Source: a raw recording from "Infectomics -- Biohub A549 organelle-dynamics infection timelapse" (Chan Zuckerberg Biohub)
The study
Live A549 human lung adenocarcinoma cells are imaged in 3D over time on Mantis, a combined label-free and light-sheet microscope, to follow organelles with and without virus. With this marker the archive has 9 uninfected fields (well A2) and 45 fields with dengue virus at MOI 5 (five other wells).

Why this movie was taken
It is one of the uninfected control fields, with no virus or vehicle added; it was not picked for what it shows and may be uneventful. Left: fluorescence, green = TOMM20 (mitochondria), magenta = pAL40 (viral infection reporter). From general knowledge, not the record, such sensors are anchored in the endoplasmic reticulum and move into the nucleus when cut by the viral protease. Right: label-free phase of the same field, one plane. 67 frames, 30 min apart, from 4 to 37 h after the other wells were infected; 0.227 µm per pixel. Fluorescence is a projection that may not span the full cell depth, shown with gamma 0.7 and fixed contrast; the brightest parts can saturate. Bleaching, drift and focus are uncorrected. Fields of this well may overlap.

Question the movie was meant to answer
Without virus, how do the cells, their mitochondria and the reporter's distribution behave over this period, as a baseline for the infected wells?

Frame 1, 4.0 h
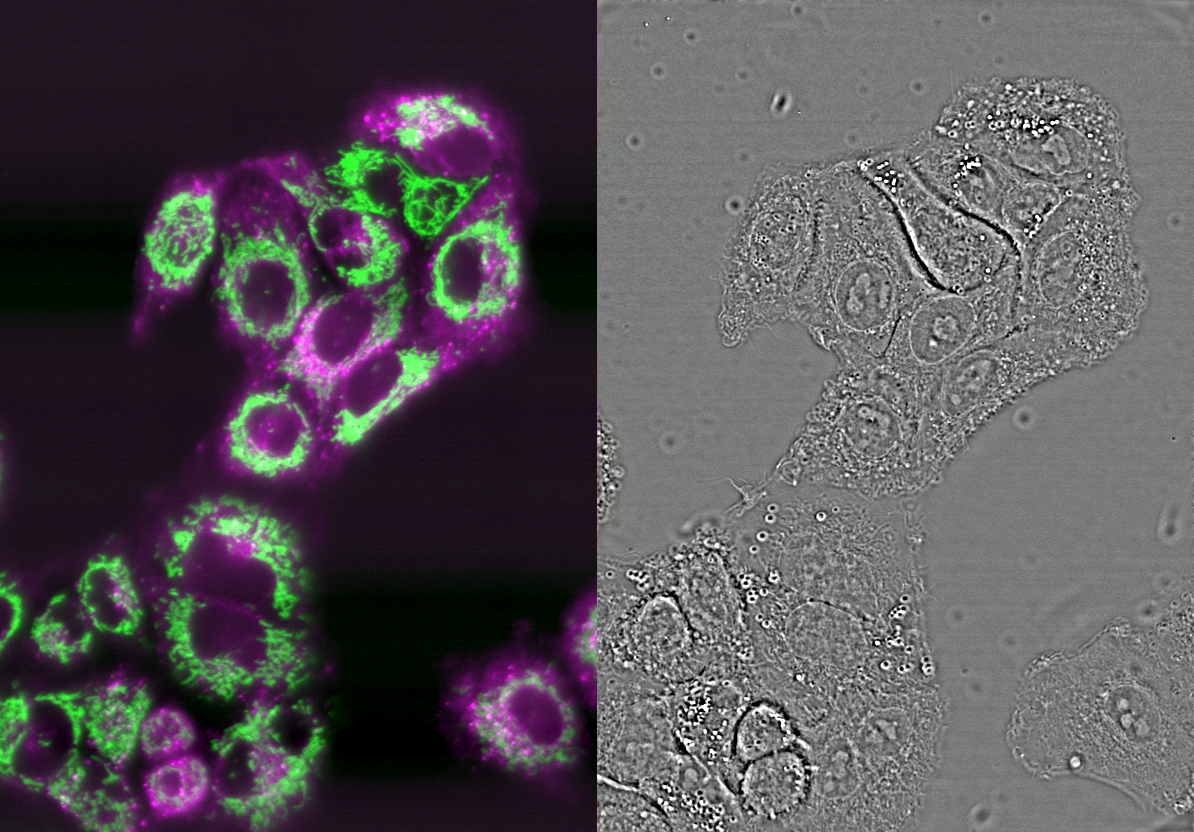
These A549 cells, a lung adenocarcinoma line, grow as flat epithelial islands, and without virus they should keep crawling, dividing and remodelling their mitochondria. TOMM20, a receptor of the outer-membrane import machinery, outlines those mitochondria. The pAL40 reporter probably sits on the endoplasmic reticulum until a viral protease cuts it and frees it to enter the nucleus. With no protease here, the field tests how much reporter distribution and mitochondrial shape vary on their own.

At 4 h most cells look healthy: they are well spread, with smooth oval nuclei and prominent nucleoli in phase. Mitochondria crowd around the nuclei as dense collars of short tubules, leaving the thin cell margins sparse, while one small cell in the upper island carries longer, interlinked filaments. Most nuclei are dimmer in reporter than the surrounding cytoplasm, as expected for uncut sensor; their faint haze may come from ER above or below in the projection. The reporter also forms puncta and patches beside nuclei, possibly Golgi or lysosomal pools, and its level differs widely between neighbours, so brightness alone cannot signal infection. Two small, rounded, reporter-rich cells lie side by side in the lower island; they could be recent daughters or poorly attached cells, which later frames may settle.

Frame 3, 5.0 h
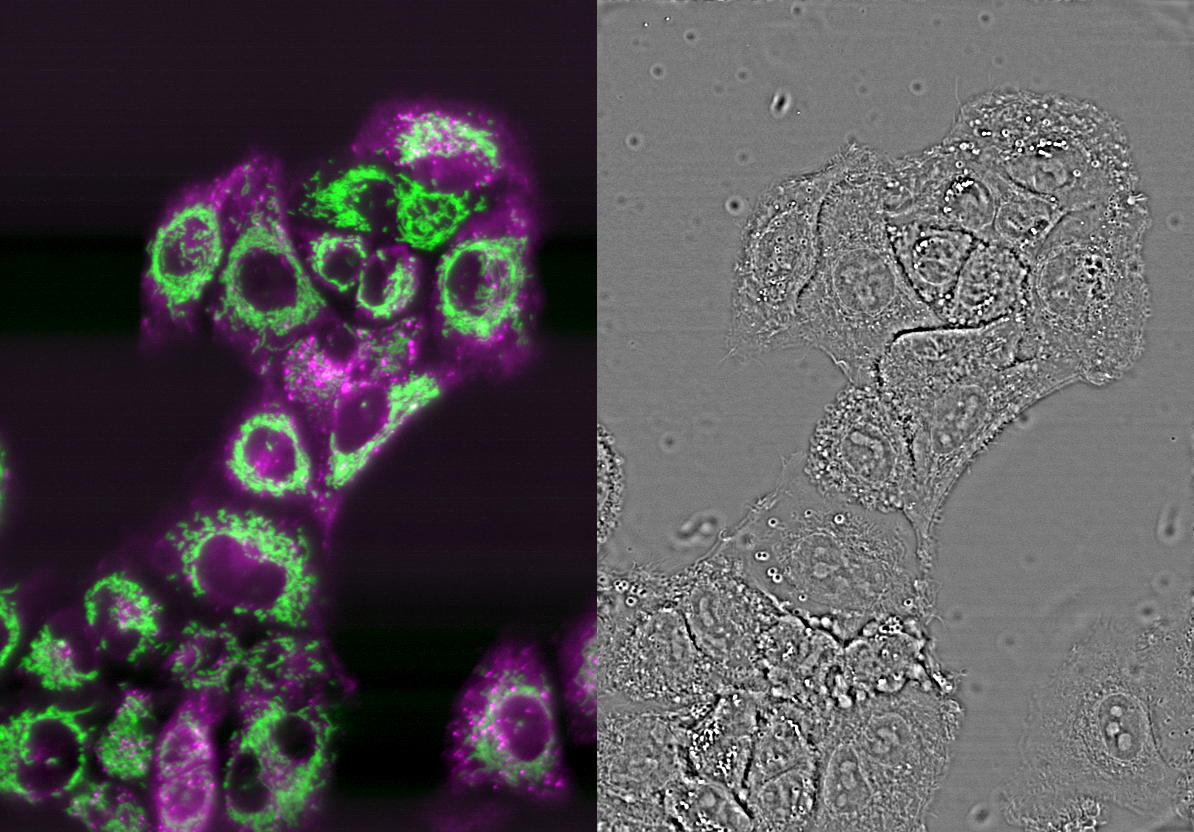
The A549 cells are cycling actively. In the upper island, a cell already pulling in its edges at 4 h has become two small, round daughters by 4.5 h, and by 5 h both are flattening against each other with nuclei reformed. Each inherited a compact share of TOMM20-labelled mitochondria, which re-form collars as the daughters spread.

A broad, flat cell in the lower island follows: it contracts at 4.5 h and becomes two blebbing masses with separate mitochondrial groups at 5 h. The blebs probably mark cortical contractility around cytokinesis, not death. Just below the new upper pair, another cell has drawn in its border and scattered its mitochondria and reporter puncta, so it may be entering mitosis.

The two reporter-rich round cells have spread and elongated side by side, supporting recent daughters over poor attachment. The new upper daughters' nuclei stay reporter-poor, so division has not produced a lasting nuclear signal resembling sensor cleavage.

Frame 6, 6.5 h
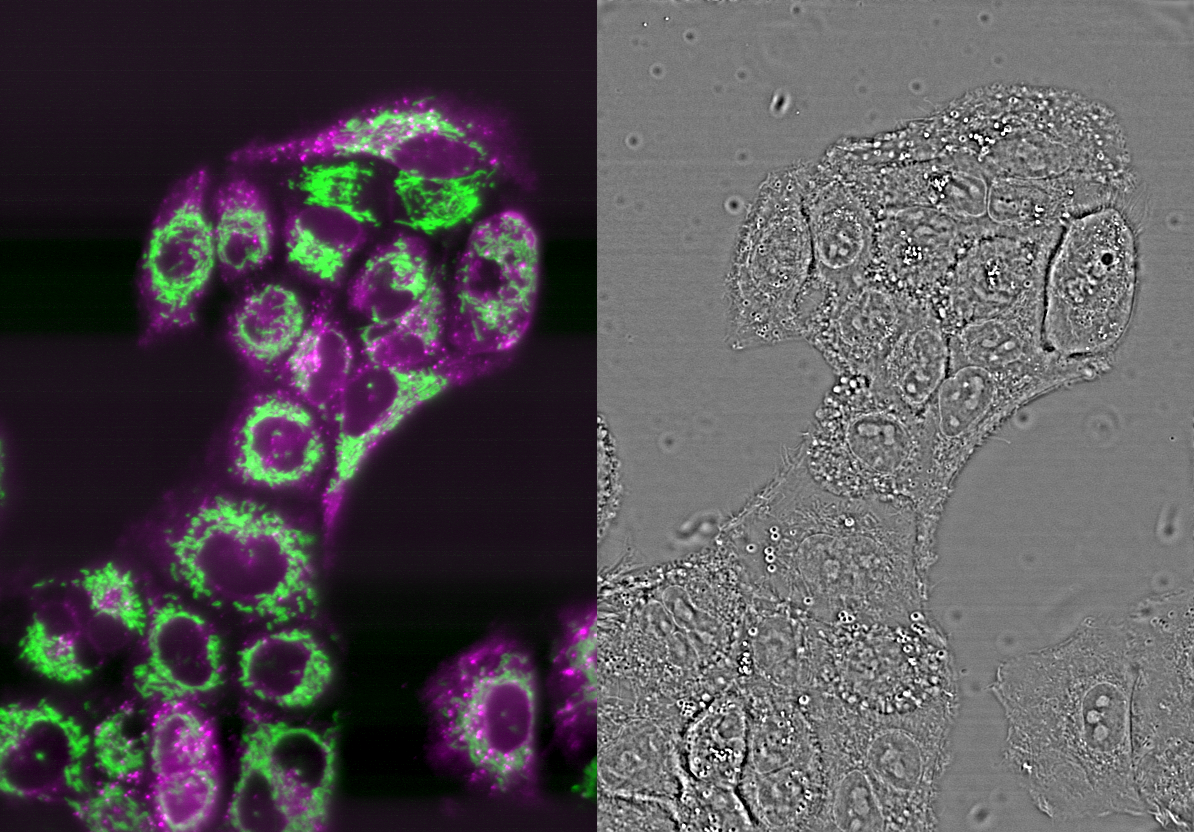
The A549 cells complete two more divisions here, so this control island is in active growth. The broad cell left of the earlier upper pair rounds into a sphere at 5.5 h, with its mitochondria in a peripheral shell. By 6 h it is two daughters, which have respread with nuclei and TOMM20 collars by 6.5 h. The suspected mitotic cell below that pair is confirmed: two small round daughters at 5.5 h flatten by 6.5 h. The blebbing pair in the lower island has smoothed and spread by 5.5 h, supporting cytokinesis over death.

In the older upper daughters, mitochondria gather in compact, one-sided clumps, so clustering can occur without virus. The cell at the island's right edge has drawn in and dispersed its mitochondria at 6.5 h, probably entering mitosis; nucleoli appear to persist.

The top cell extends a reporter-rich sheet along the island's edge. New daughter nuclei remain reporter-poor, with no cleavage-like accumulation.

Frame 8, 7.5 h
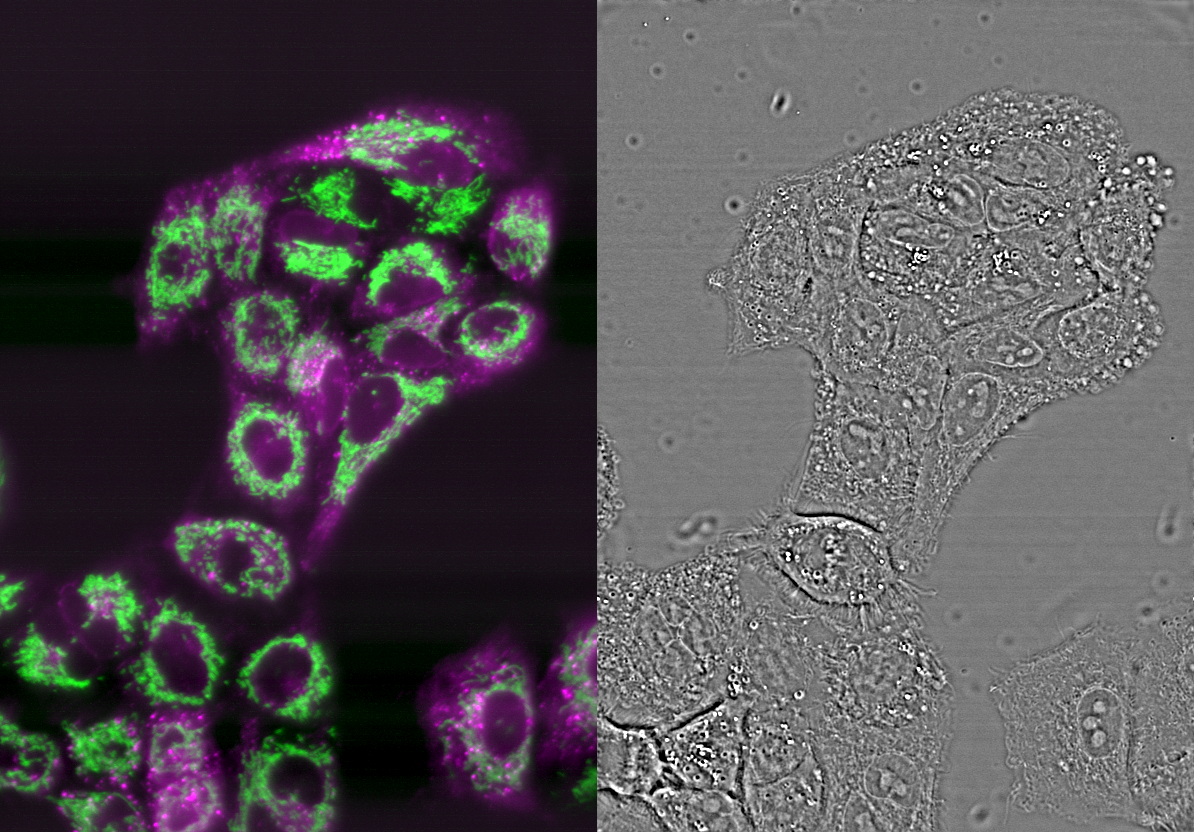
The cell at the island's right edge divides, confirming the suspected mitosis. By 7 h it has become two small round daughters with separate mitochondrial groups, and by 7.5 h both have flattened and spread apart. Small blebs line their free outer edges, probably from cortical contractility still relaxing as adhesion returns. The lower daughter already has a TOMM20 collar around a reporter-poor nucleus. In the upper one, mitochondria and reporter overlap the nuclear region in projection, so its nuclear level cannot be judged.

The broad cell bridging the two islands is still flat at 7 h, then contracts sharply by 7.5 h. Fine fibres remain attached around its new border, its outline is sharp in phase, and its mitochondria spread from a loose collar into a shorter, dispersed network. It is probably entering mitosis, leaving retraction fibres on the substrate as it rounds. A large, flat cell at the far left edge of the lower island contracts in the same half hour and disperses its mitochondrial collar, so it may be entering mitosis too.

Older daughters keep compact, one-sided mitochondrial caps, so this arrangement can outlast immediate respreading without virus.

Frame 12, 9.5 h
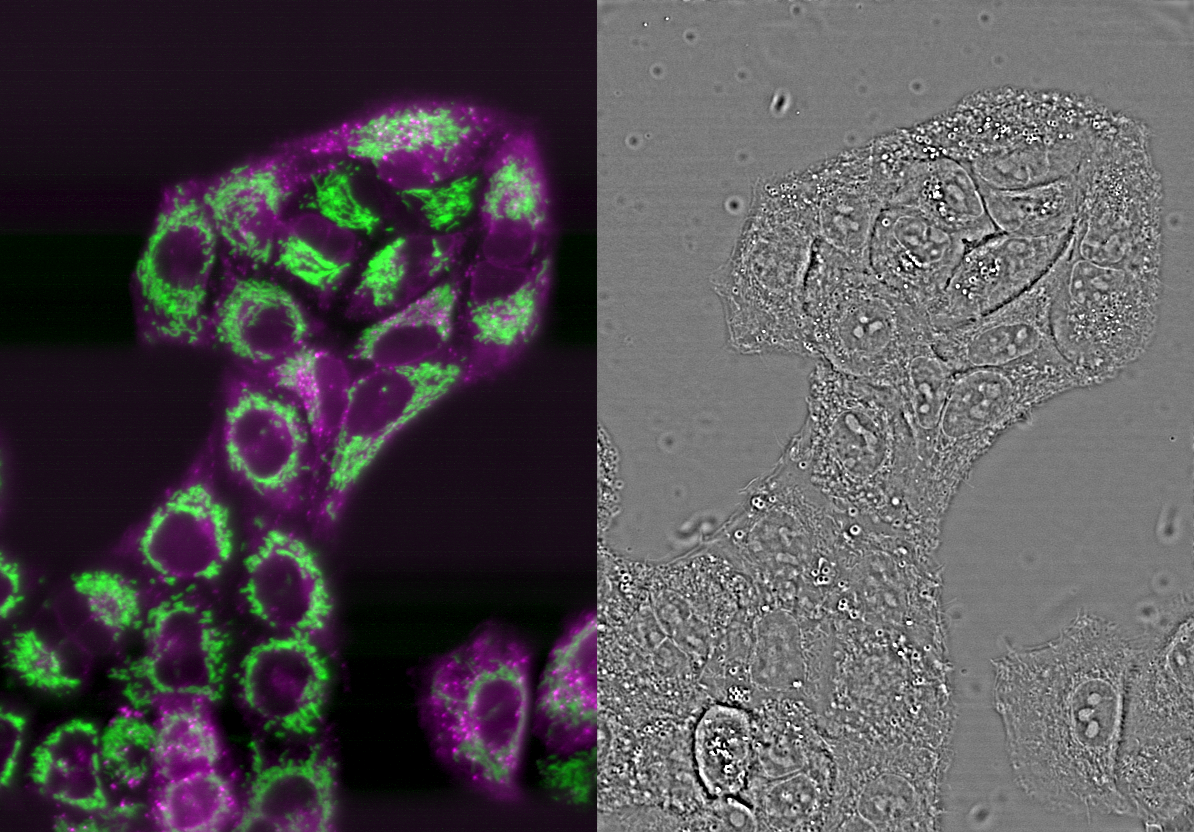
The broad bridging cell has divided, confirming the suspected mitosis. By 8 h two daughters occupy its place, with short mitochondria radiating around small nuclei; by 9–9.5 h they are flat, their nuclei are larger and TOMM20 collars nearly encircle them. Nuclear growth after mitosis generally reflects chromatin decondensation and renewed import. Reporter over these nuclei stays below the perinuclear cytoplasm from 8 to 9.5 h, at about three quarters of it in the left daughter and half in the right, so even sisters differ without any sensor cleavage to explain it. At the lower island's left edge, the contracted cell has probably divided as well: two smaller cells with TOMM20 collars lie there at 8 h.

The right-edge daughters have lost their blebs and rejoined the epithelial margin. From 8.5 h their nuclei lie beside their shared border while mitochondria gather on opposite outer sides. The upper nucleus, now unobscured, shows no reporter accumulation.

In the island's centre, one older daughter's partial collar also condenses into a lateral clump by 9.5 h. Borders there sharpen in phase, probably because crowded cells are becoming taller. In the lower island, the compact cell beside the reporter-rich pair stays sharply outlined, as it has since about 5 h, without dividing, so compaction alone does not identify mitosis.

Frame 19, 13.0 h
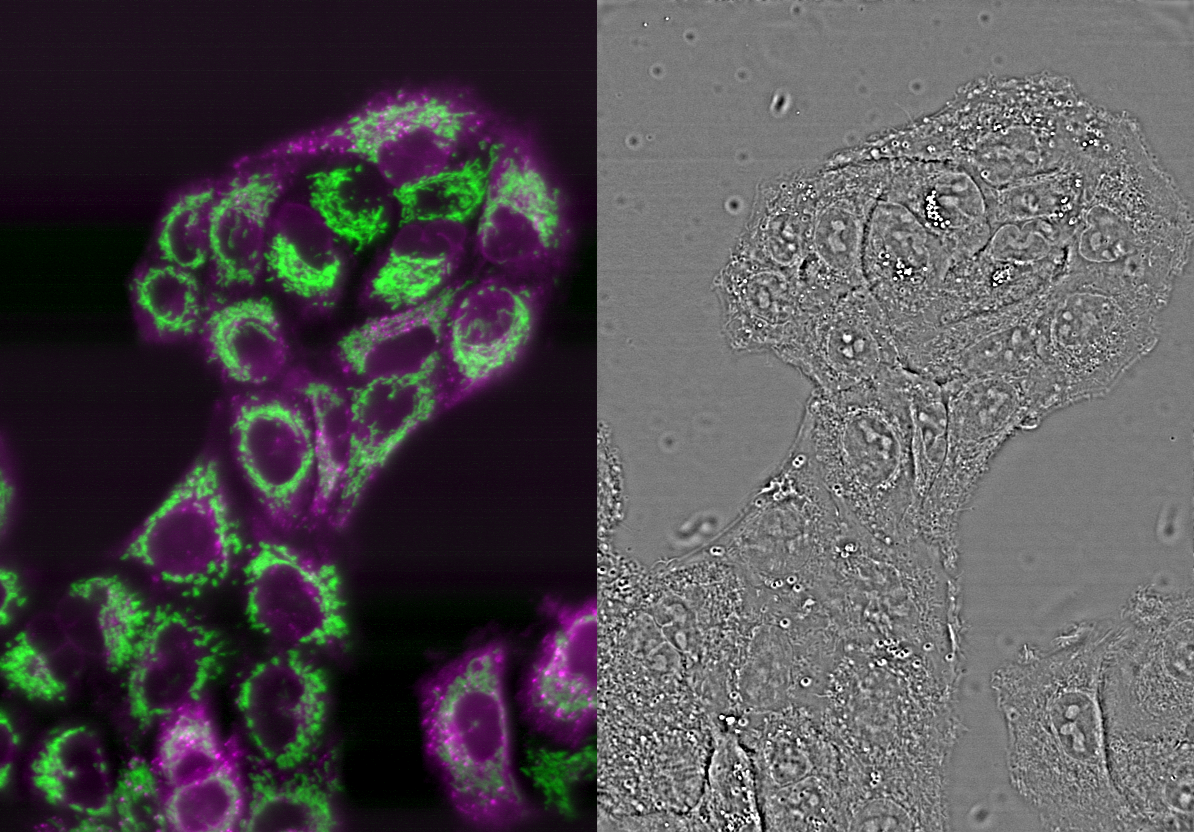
The upper island is still proliferating, and its leftmost cell goes through another rapid division. Still flat at 10 h, it is a sphere by 10.5 h with mitochondria dispersed through it. By 11 h it has become two rounded daughters, each with its own mitochondrial share. By 12 h both have flattened back into the margin, and TOMM20 collars surround their reporter-poor nuclei.

Some cells slowly loosen their one-sided mitochondrial clumps. The lower right-edge daughter's network extends around its nucleus between 12 and 13 h. One of the two TOMM20-bright cells under the island's top edge, which has not divided since 4 h, also opens its patch into a frame by about 12.5 h, while the central daughters keep dense crescents. Clustering is therefore reversible and is not only a legacy of recent division, perhaps changing as cells spread and their microtubule arrays reorganise.

The compact lower-island cell becomes narrower and pointed without dividing, probably squeezed or pulled by neighbours. In the separate lower-right cell, reporter over the nucleus rises from about half to two thirds of the perinuclear level; with the cytoplasm still brighter, overlying ER is more likely than cleavage.

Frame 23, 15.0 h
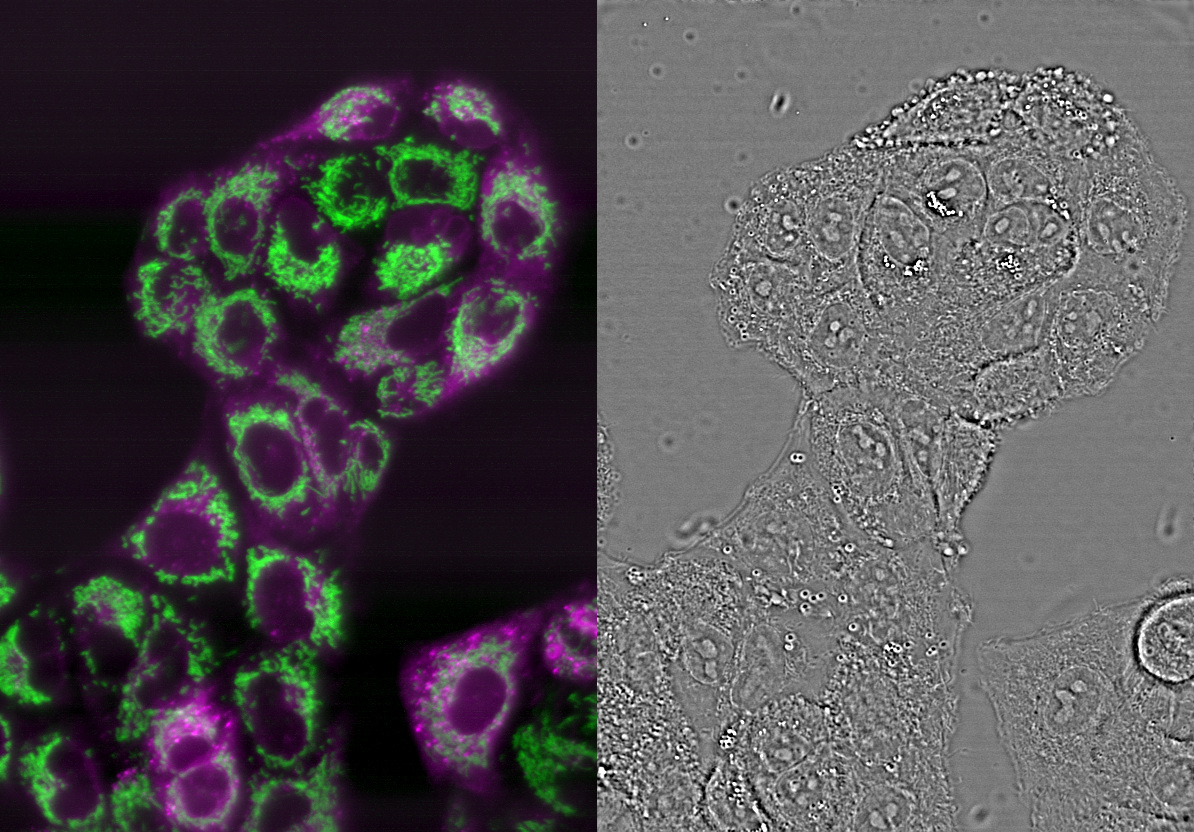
Two more A549 cells divide, and the daughters separate roughly along each mother's long axis, as expected when cell shape helps orient the spindle. The top cell, flat at 13.5 h, is an ovoid with a mitochondria-poor centre by 14 h, probably where the spindle and chromosomes exclude organelles. By 14.5 h it is two round daughters; by 15 h they are respreading with blebbing edges, and both inherited TOMM20-labelled mitochondria and reporter-rich membranes. The cell at the right of the island's neck is flat at 14 h, contracts by 14.5 h and has two well-separated daughters by 15 h, so this mitosis takes about an hour or less.

The reporter-rich cell at the far right edge rounds into a sphere at 15 h, probably entering mitosis. Its neighbour has spread, and reporter over its nucleus eases back from two thirds to just over half of the perinuclear level, as expected if ER lying over the nucleus thins.

The mitochondrial frame of the TOMM20-bright cell widens around its nucleus while crescents persist in the central daughters, so clumps resolve cell by cell.

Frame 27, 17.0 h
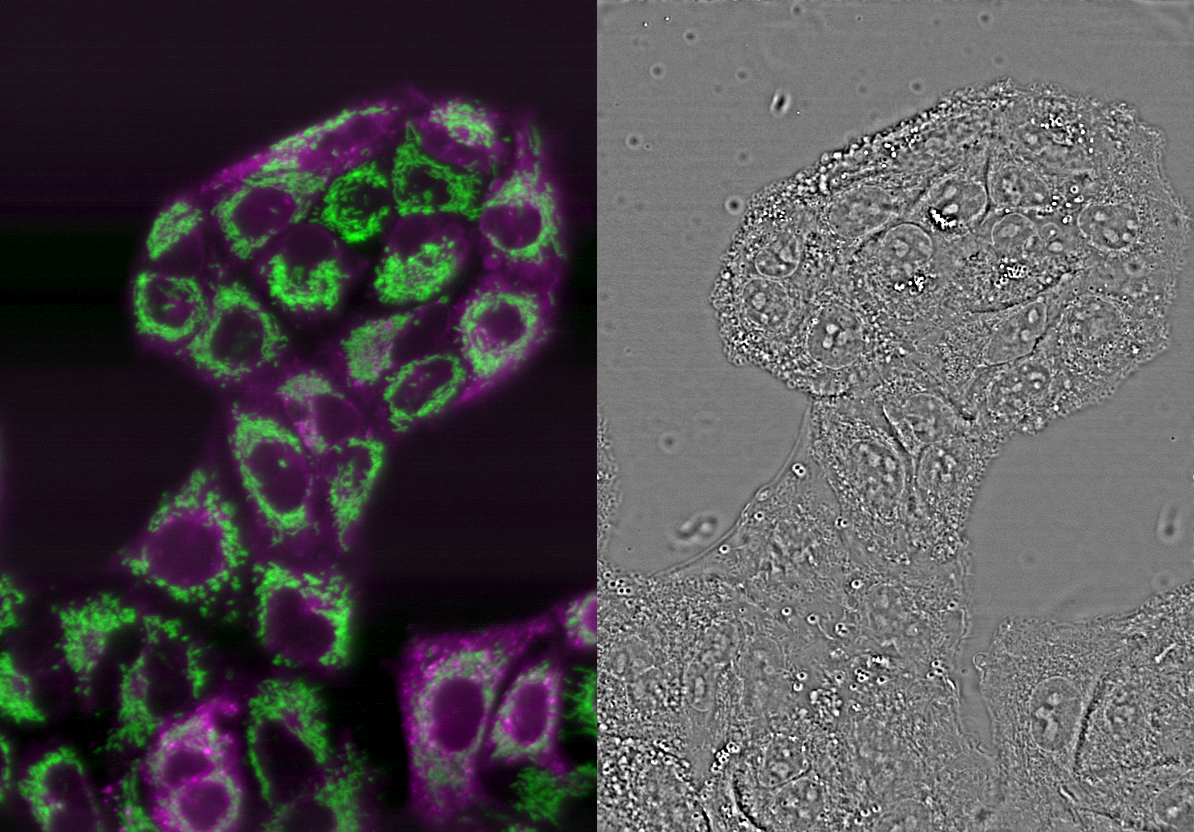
The A549 cells mostly finish recent divisions here; I see no new mitotic rounding. The far-right sphere does divide: by 15.5 h it is two small reporter-rich daughters. The one in full view flattens into an elongated cell by 17 h, its nucleus still dimmer than the surrounding cytoplasm, so there is no cleavage-like accumulation.

In the pair at the island's neck, the upper daughter wraps its mitochondria into a nearly complete ring by 16 h. Its lower sister forms an irregular collar that has become lopsided by 17 h, showing how sisters can diverge. The squeezed neighbour beside it regains a rounder nucleus as room opens up.

The top sisters diverge too. The left one stretches along the island's edge, drawing mitochondria into long filaments parallel to it and smoothing the contour, probably under tension along the margin. The other stays compact. A leftmost daughter's collar also collapses into a lateral patch, so mitochondrial layout changes in both directions as cells change shape.

